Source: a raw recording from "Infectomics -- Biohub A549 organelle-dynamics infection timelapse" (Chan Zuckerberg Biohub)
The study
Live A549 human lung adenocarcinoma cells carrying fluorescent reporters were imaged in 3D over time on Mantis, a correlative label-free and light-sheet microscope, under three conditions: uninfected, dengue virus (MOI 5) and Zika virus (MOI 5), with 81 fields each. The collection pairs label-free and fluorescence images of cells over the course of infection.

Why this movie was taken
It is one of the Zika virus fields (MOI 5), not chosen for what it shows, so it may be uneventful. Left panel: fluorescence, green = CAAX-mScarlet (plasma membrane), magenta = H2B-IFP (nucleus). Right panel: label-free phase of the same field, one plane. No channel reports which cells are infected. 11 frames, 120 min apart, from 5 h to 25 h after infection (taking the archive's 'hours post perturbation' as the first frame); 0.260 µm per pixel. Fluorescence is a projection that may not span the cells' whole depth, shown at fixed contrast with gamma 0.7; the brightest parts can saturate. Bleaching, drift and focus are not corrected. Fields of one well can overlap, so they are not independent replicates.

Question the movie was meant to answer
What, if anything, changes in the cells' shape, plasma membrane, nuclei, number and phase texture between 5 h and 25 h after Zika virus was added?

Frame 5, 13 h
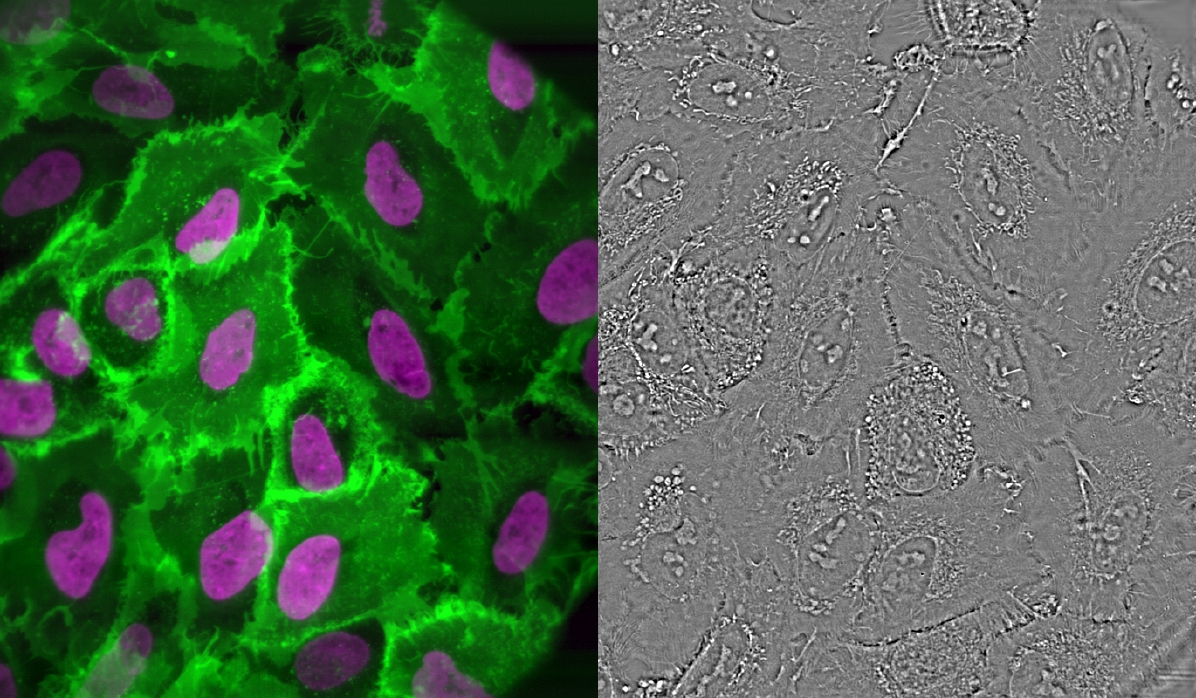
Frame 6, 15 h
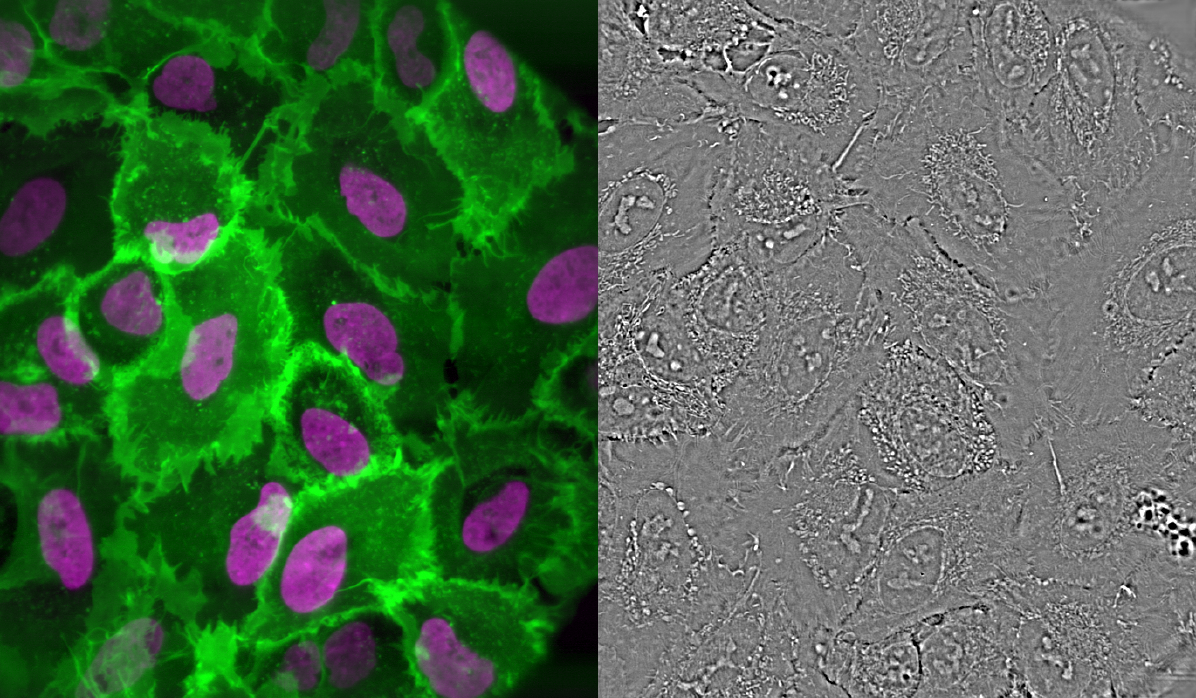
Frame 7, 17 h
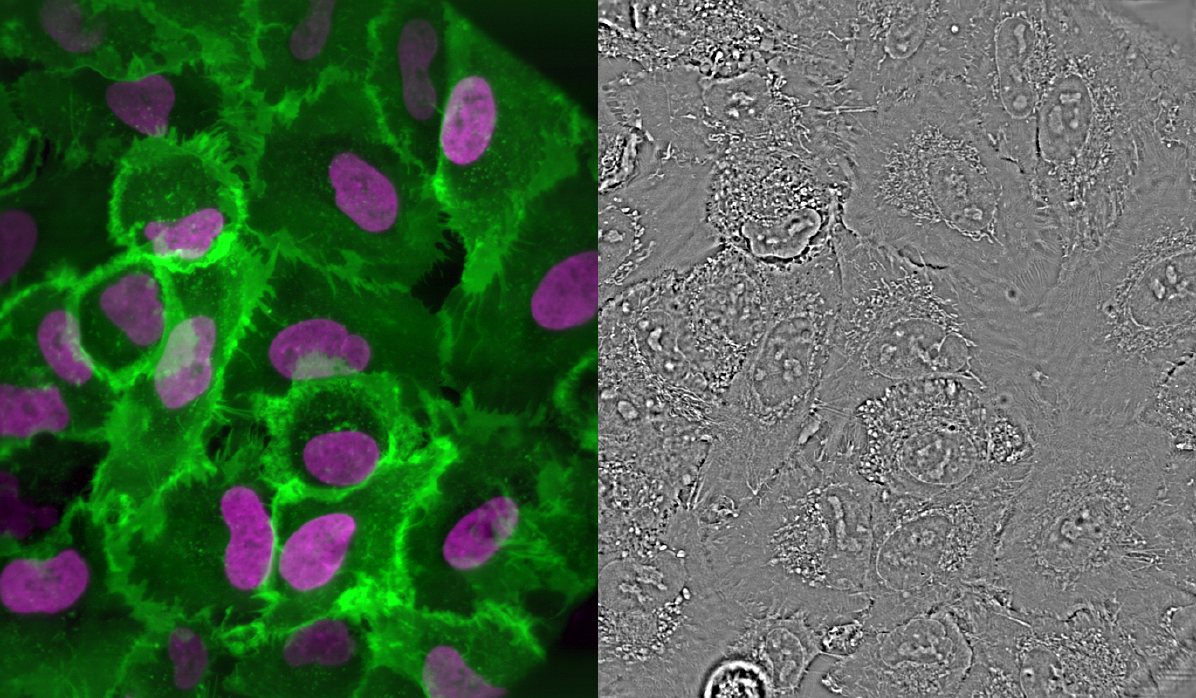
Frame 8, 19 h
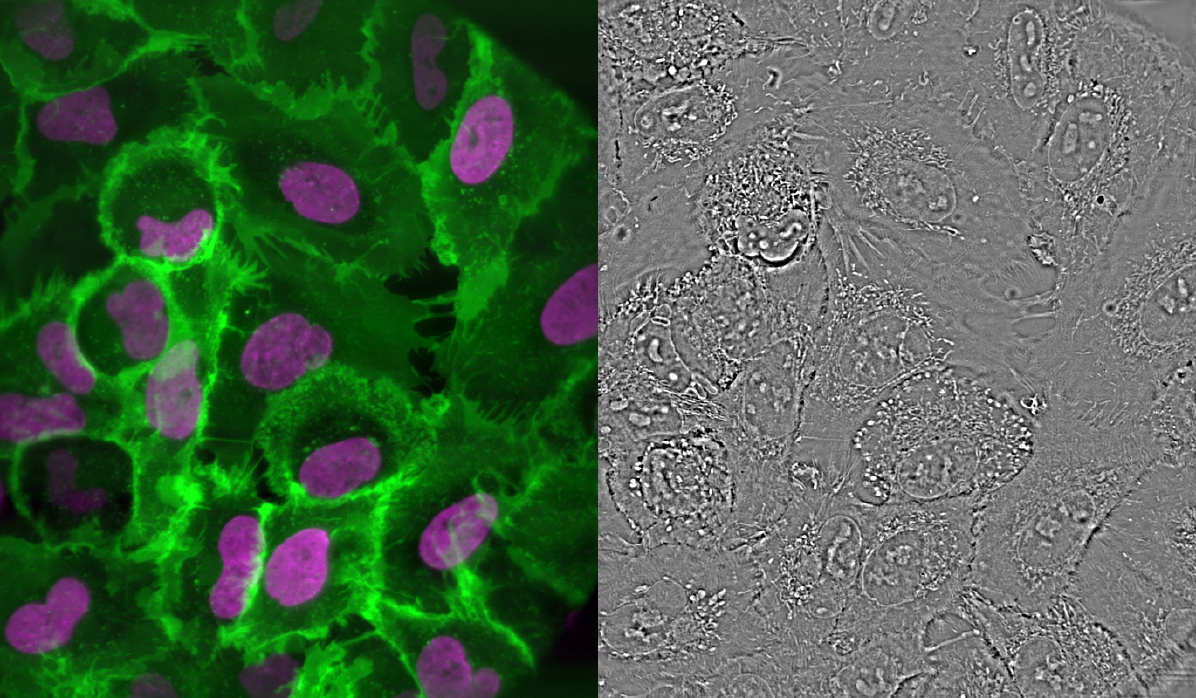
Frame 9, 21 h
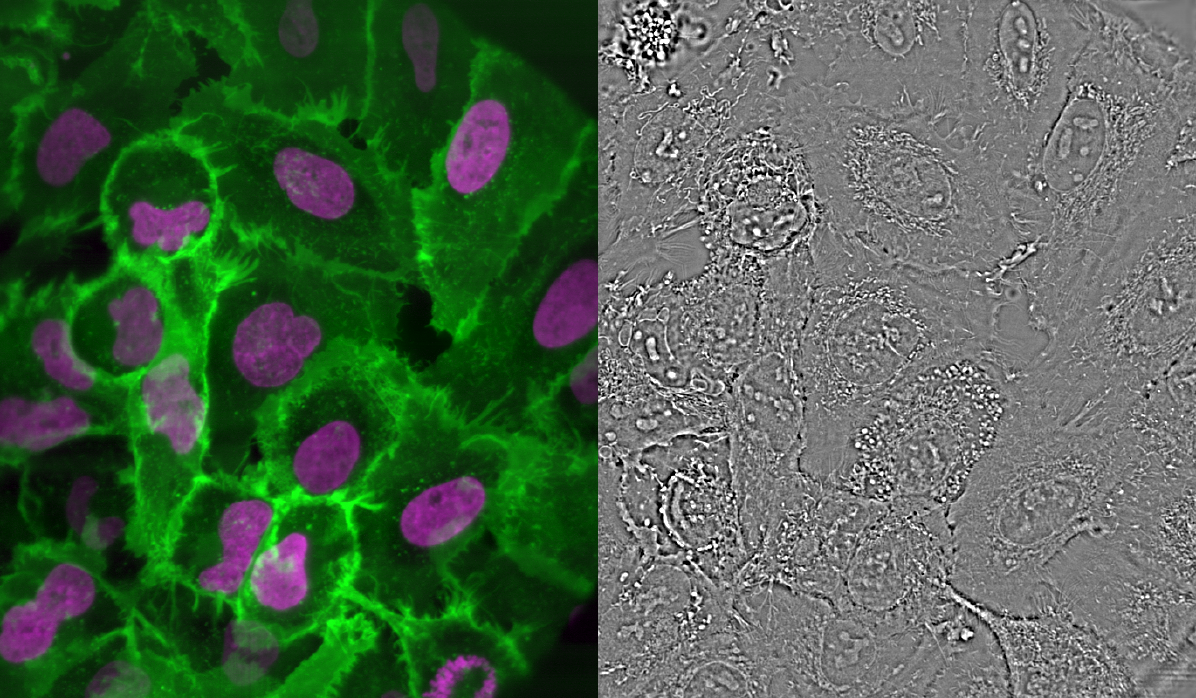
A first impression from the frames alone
Separate cells converge on one architecture: a CAAX-poor cytoplasmic disc, a bright rim and an eccentric, bent nucleus. The notes treat these cells one by one, but they share a layout. CAAX is low in a round juxtanuclear zone, bright at its border, and the nucleus lies to one side, indented in at least three. Onset is staggered: both granular cells by about 13 h, the notched-nucleus cell at 15-17 h, the left-edge cell at 19 h. The zone is granular or coarse in phase, so it is full of material, not empty. Zika is known to gather remodelled ER beside the nucleus, and a large organelle mass excluding CAAX-bearing membrane could look like this. A thick, rounded cell with lipid droplets or lysosomes could look the same. One uninfected field also has a ringed, rounded cell, so only the frequency, timing and contents of the zone could point to virus.

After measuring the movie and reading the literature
One cell rounds up; its nucleus bends
Of four cells said to converge on one shape after Zika virus was added, only one is seen changing into a dark, bright-rimmed round cell with a bent nucleus; dark ringed cells also occur without virus, and no channel shows whether any of these cells is infected.

What could not be tested comes first. No z-stack was available, so cell height is unknown; no channel marks infection, ER or viral RNA; each condition is one well.

The first reader said four cells converge on a CAAX-poor juxtanuclear disc, a bright rim and a displaced, bent nucleus. All four have a dark interior and bright rim, and three of four have a bent nucleus. Only one of four, the notched cell, is seen to acquire the layout. From 13 to 21 h its rim/interior CAAX rises from 2.3 to 4.0 and its nuclear solidity drops from 0.96 to 0.84-0.87; phase roughness doubles. It rounds up, with only a modest fall in hand-traced footprint, 946 to 803 square micrometres; automatic diameters do not show shrinkage. Its nucleus was already off-centre before that, and the ring weakens at 25 h.

The two granular cells are already ringed, dark and granular at 5-9 h, and the left-edge cell enters already dark. Staggered onset in four cells is therefore not supported.

A distinct disc is not shown: the traced ring encloses the nucleus. A CAAX ratio I first used to argue that the dark area is the whole cell does not separate ringed from other cells, so I no longer count it. Projection alone could make such a ring, through dim face-on membranes and bright side walls, and that remains my preferred explanation, at about 70%.

Ringed cells are not specific to virus: 15 distinct late cells in three Zika fields, 16 in two uninfected and 11 in one dengue. Ringed cells with a bent nucleus number 6/15, 2/16 and 1/11. That contrast is exploratory: p=0.049 against both others and 0.11 against uninfected alone, with a cut-off chosen afterwards and weaker at a looser cut. Zika bent-ring cells are also rougher in phase, but so are other cells in those fields, so focus or well differences may contribute. Bent nuclei occur in an uninfected rosette and in dengue at 5 h.

There is no source paper. Zika viroplasms beside concave, bean-shaped nuclei are published (PMC8699624), and one-sided Zika replication clusters are known in A549 (PMC13288479). The notched cell resembles these, but resemblance is not a test; I put a viroplasm cause for the bending at about even.

What remains is one well-documented cell sequence and a weak enrichment. Stacks of these cells, then dsRNA and ER staining after live scoring across all fields and more wells, would decide it.

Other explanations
1. Ordinary organelle mass or neighbour pressure bending the nucleus. FOR: bent nuclei in an uninfected rosette and in dengue at 5 h; 2/16 uninfected ringed cells pass the bent cut, though by eye lobulated or dim rather than bean-shaped; nuclei at the left of the main field are bean-shaped at 11-13 h and smooth at 15 h (identity by eye). AGAINST: fewer bent ringed cells outside Zika. About 45% for the bending.
2. Pre-existing lipid-droplet- or lysosome-rich cells. FOR: U and G granular at 5 h. AGAINST: N gains texture later. Untested for contents. About 65% for U and G granules.
3. Juxtanuclear mass excluding CAAX (first reader). FOR: coarse phase in N's concave side. AGAINST: ring encloses the nucleus; dark rings occur uninfected. Not excluded without stacks. About 20%.
4. Dying or detaching cells. FOR: dying cells nearby at 23-25 h. AGAINST: N, U and L persist to 25 h without condensed chromatin. About 15%.
5. Bleaching, saturation or display. Saturation within contours <=0.5% and the frame median falls far less than N's interior: not enough for N.
6. Cell-in-cell. No second nucleus inside either ring; not excluded in projection. About 7%.

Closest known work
NEAREST: PMC8699624 (opened; Cells 2021, mainly SNB-19). Zika gathers ER into one large viroplasm beside the nucleus, in 23% of infected cells at 12 h and 79% at 24 h, and the nucleus is typically distorted to a concave bean shape; dengue appears slower. Same: bent nucleus beside a cytoplasmic mass, timing. Differs: stained viral and ER markers, other cell type, no CAAX outline or phase.
PMC13288479 (opened): Zika and West Nile replication vesicles cluster on one side of the nucleus in A549, colocalised with MTOC and aggresome markers; West Nile ~16% of cells at 16 h, ~65% at 24 h. Same: cell line, Zika, time. Differs: immunofluorescence, no membrane ring in passages read.
PMC13517270 (opened): Zika NS3 alone builds a replication-compartment-like structure. Differs: transfection.
PMC10766649 (opened): perinuclear actin, tubulin and vimentin in Zika-infected Huh7. Differs: fixed cells.
PMC12968617 (opened): perinuclear vimentin aggregates in dengue-infected U2OS. Differs: fixed cells.
PMC9640912 (opened): live dengue ER reporter. Differs: no nuclear bending in passages read.
PMC5340982: tried, not in the open collection.
LEFT AS NEW: at most a marker-free live sequence in one cell.

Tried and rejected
Unseeded ring detector: mostly cell-free gaps, missed N at 19 h in its top four; replaced by nucleus-seeded contours, which recovered N, U, G and, at 23 h, L.
Nuclear solidity over all nuclei: confounded by touching nuclei, mitoses and apoptosis; not used.
Cytoplasm/nucleus CAAX ratio as proof that the dark area is the whole cell: withdrawn as a discriminator after the control comparison.
Solidity cut: <0.95 gives 8 Zika, 4 uninfected, 4 dengue distinct cells, weakening the contrast; <0.91 gives 5, 0, 1.
Automatic linking and contours miss cells: L passes at only one time, U passes the cut at only one, and G's early contours are poor. N's footprint was hand-traced once, not blind.

